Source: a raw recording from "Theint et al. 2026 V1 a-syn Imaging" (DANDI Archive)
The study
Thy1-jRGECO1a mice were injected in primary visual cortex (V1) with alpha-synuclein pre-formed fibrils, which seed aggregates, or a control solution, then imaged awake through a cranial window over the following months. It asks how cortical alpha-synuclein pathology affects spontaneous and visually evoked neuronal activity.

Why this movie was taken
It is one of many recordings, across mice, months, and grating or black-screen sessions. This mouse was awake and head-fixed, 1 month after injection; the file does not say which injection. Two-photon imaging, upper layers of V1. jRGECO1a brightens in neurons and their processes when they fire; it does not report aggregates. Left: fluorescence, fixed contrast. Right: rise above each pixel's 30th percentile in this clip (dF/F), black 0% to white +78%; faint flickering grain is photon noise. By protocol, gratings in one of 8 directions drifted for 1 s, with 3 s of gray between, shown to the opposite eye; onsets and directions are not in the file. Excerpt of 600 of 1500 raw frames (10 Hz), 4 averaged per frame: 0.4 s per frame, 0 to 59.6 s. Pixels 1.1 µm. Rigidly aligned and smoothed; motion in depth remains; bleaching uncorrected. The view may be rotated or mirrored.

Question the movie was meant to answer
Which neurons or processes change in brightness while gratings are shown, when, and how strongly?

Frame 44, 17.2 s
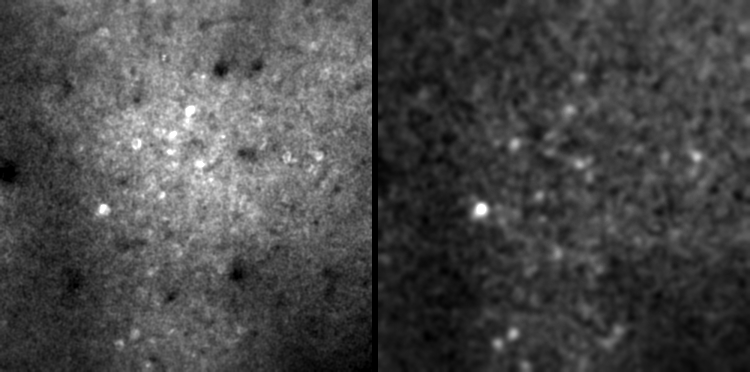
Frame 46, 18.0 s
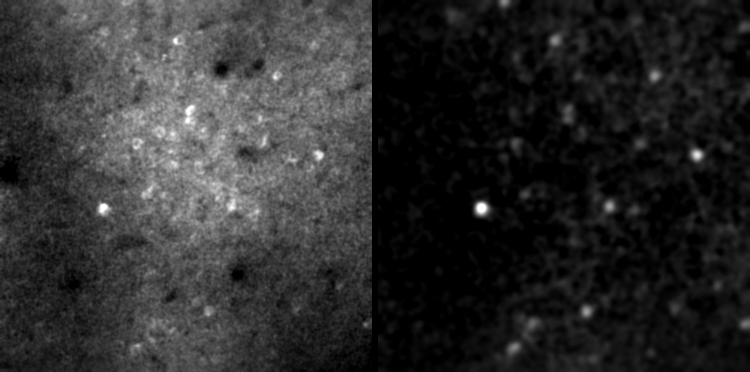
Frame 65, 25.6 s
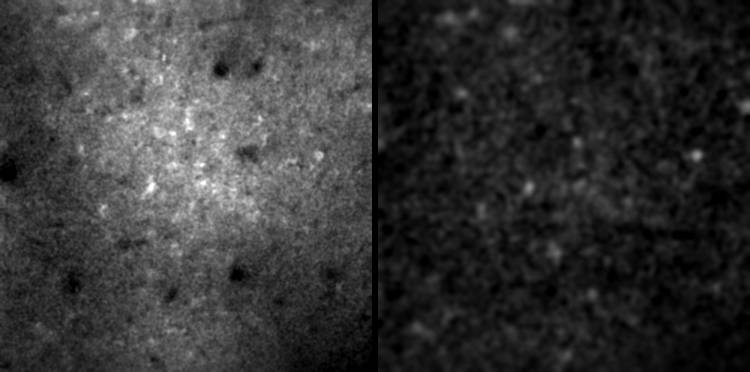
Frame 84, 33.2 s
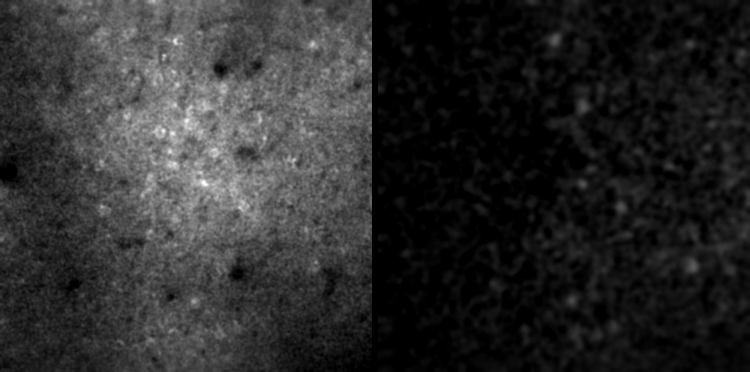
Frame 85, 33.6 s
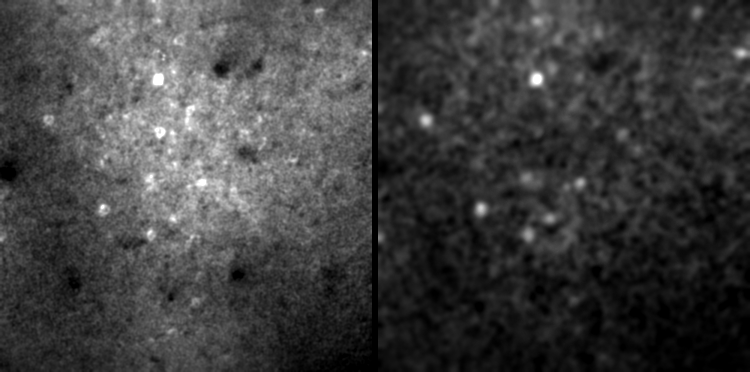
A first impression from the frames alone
The dominant set of neurons switches near 33 s and switches back near 54 s. Seen: the upper-central and outer-left neurons recur until about 32 to 34 s (outer-left raised in the sheets at 11.6, 13.6, 17.2 to 18.4, 23.6, 28.8 and 33.6 s). The upper neuron, opposite-edge neuron and central soma then dominate, while the upper-central cell is at most moderate and the outer-left cell is not clearly raised. By 54.4 s the first two are active together again and the central soma has receded. The notes list each cell's bursts but not this coordinated change. Inference: roughly 20 s epochs could reflect a change in arousal, running or network state that favours one intermingled ensemble. The main rival is a slow drift in depth that trades some somata for others. Exceptions exist: the central soma peaked at 9.6 s.

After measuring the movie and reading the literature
Apparent cell-group switch is chance timing of bursts
Five bright brain cells in one minute of film seem to hand activity from one group to another and back, but the exchange is not clean, 126 other active spots show no sign of it, and splits at least as large can be picked out of time-scrambled traces.

The first reader saw five bright neurons in mouse visual cortex divide one minute: an upper-central and an outer-left cell to about 33 s, then a central soma with an upper and an edge cell, then the first pair again from 54 s. Deciding the cause needs running, pupil and stimulus records and a z-stack, none available. What follows tests only whether a coordinated switch is there.

The tendency is. All five cells differ in the stated direction, and together they pass in the reader's own window (p 0.0016), whatever cell radius or surround correction I used (9 of 9). Alone, one of five passes, the central soma (p 0.027).

The clean exchange is not. At 33.6 s the outer-left, upper and edge cells, from opposite groups, fire together. The upper cell has no event after 43 s. The upper-central cell is quiet at 33-43 s but recovers, fully or partly depending on threshold, by 43-54 s. It and the central soma overlap slightly less than independence predicts at all four thresholds (15 frames versus 17 at the middle one), far from exclusion.

The field does not join in. Among 126 other active sites the window has no effect (p 0.86), though the test finds a modest effect injected into 15% of them. A free-window version found slow co-fluctuation in five of five other movies but not here, so it is not blind.

Choosing by eye costs most of the significance: 0.0016 becomes 0.07 with free boundaries, and the best split among twenty cells is unremarkable (p 0.25). All 1000 scrambled sets held a split at least as large as the reported one, a lenient comparison. Some results lean the other way: three co-firing or opposing pairs are significant without correction, and the other sites track the five-cell axis at p 0.10.

Depth is unlikely to have stepped at 33 or 54 s: quiet structure matches across windows, and a synthetic 10% change would show. But structural changes share 52% of the outer-left and 40% of the upper-central cell's variance, and removing them almost abolishes the outer-left difference. The combined fixed-window effect survives (p 0.0017). Leaked activity could produce that sharing too.

Gratings drive some activity: a 4 s rhythm appears in four of four grating movies and neither of two black-screen ones, but no burst can be assigned to a direction.

The excerpt holds one switch and a six-second return. Slow opposing groups tied to arousal are known from long recordings, and the source paper could not be opened. My inference is post hoc grouping of bursty cells.

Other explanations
1. Depth or focus change (about 8% as main cause; raised after).
For: five structural components explain 52% of OL, 40% of UC and 23% of EDGE variance, vs 7-11% for shifted traces (CS 11%, UP 8%, at chance); median 19% over 128 sites. Removing them takes OL from -0.34 to -0.08 SD, so OL's part of the 'switch' may not be independent of focus. These components may also contain activity leaking past my mask, which I cannot separate. The first follows UC (r 0.52) and overall brightness (r 0.60). Structure in 54-60 s is slightly less like earlier blocks (0.740-0.744 vs about 0.75), dipping near 57-59 s.
Against a step at 33 or 54 s: quiet structure is as alike across windows as within (0.7515, 0.7525, cross 0.7507); a synthetic 10% swap in the window gives gap -0.0070 vs real -0.0013. None of the first five components follows the window (|r| 0.19 or less). UC, CS, UP and EDGE keep their differences after removal (-0.57, +0.94, +0.53, +0.37). The synthetic control is not a z-stack.

2. Arousal, running or network state (about 5%). For: known elsewhere; EDGE-UP and EDGE-CS co-fire. Against: no effect at the window in 126 other sites. No behaviour record.

3. Stimulus order, e.g. preferred directions clustering by chance (about 7% as main cause; likelier for single bursts). For: a 4 s rhythm, the trial period, in 4 of 4 grating movies (2.0, 3.3, 5.4, 5.0 times neighbouring frequencies) and 0 of 2 black-screen movies (0.92 each); weakest here. Against: onsets and directions unknown, so no cell can be assigned.

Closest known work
Nearest opened: PMC6458908 (passages read), Okun et al. 2019. Neurons in mouse medial prefrontal cortex have infraslow rates, some anticorrelated with the population, with two groups coupled positively or negatively to pupil. Same: the tens-of-seconds opposing groups the reader proposes. Differs: electrophysiology, another area, long recordings, measured pupil, a population effect. Nothing is left as new here.

PMC5766587 (passages read): two anti-correlated ensembles at slow timescales in isolated mouse somatosensory cortex; in vitro, laminar and population-wide.

PMC8376248 (passages read): stable and transient V1 layer 2/3 ensembles in awake mice, spontaneous and grating-evoked; followed over days; I saw no 20 s switch in the passages read.

PMC8643497 (passages read): striatal alpha-synuclein fibrils raise whisking-associated correlations in S1; also uses circularly shifted traces as null. I saw no switching groups in the passages read.

PMC7318612 (abstract in search only): z-motion artefact correction; relevant to rival 1.

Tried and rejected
- A depth step at 33 or 54 s: not found. Frame-scale structural change does share variance with OL, UC and EDGE, so depth is not excluded.
- Duplicated frames: none. Saturation: present in UC and CS, affects peak height only.
- Processing: averaging 4 raw frames (0.4 s) and 1 px smoothing cannot create a 20 s epoch. The 30th-percentile baseline is fixed over the clip, so it cannot either. Single-plane imaging leaves depth motion. The excerpt matters most: 600 of 1500 raw frames, chosen without the rest, holds one switch and one 6 s return, and more frames could strengthen or erase the pattern.
- The frames-per-threshold claim that UC fully recovers by 43-54 s was narrowed after a check.
- Best population window here is 16.8-43.6 s, not 33-54 s, p 0.12-0.13.
- Automatic site detection missed UC, CS and EDGE; I added all five by hand and re-ran the selection test.
- Quiet-frame patch correlations around single cells: UC A-B 0.924, A-C 0.846, others 0.83-0.93; six-frame averages, too noisy to judge depth.
- Folding named cells at 4 s: inconclusive without onsets.

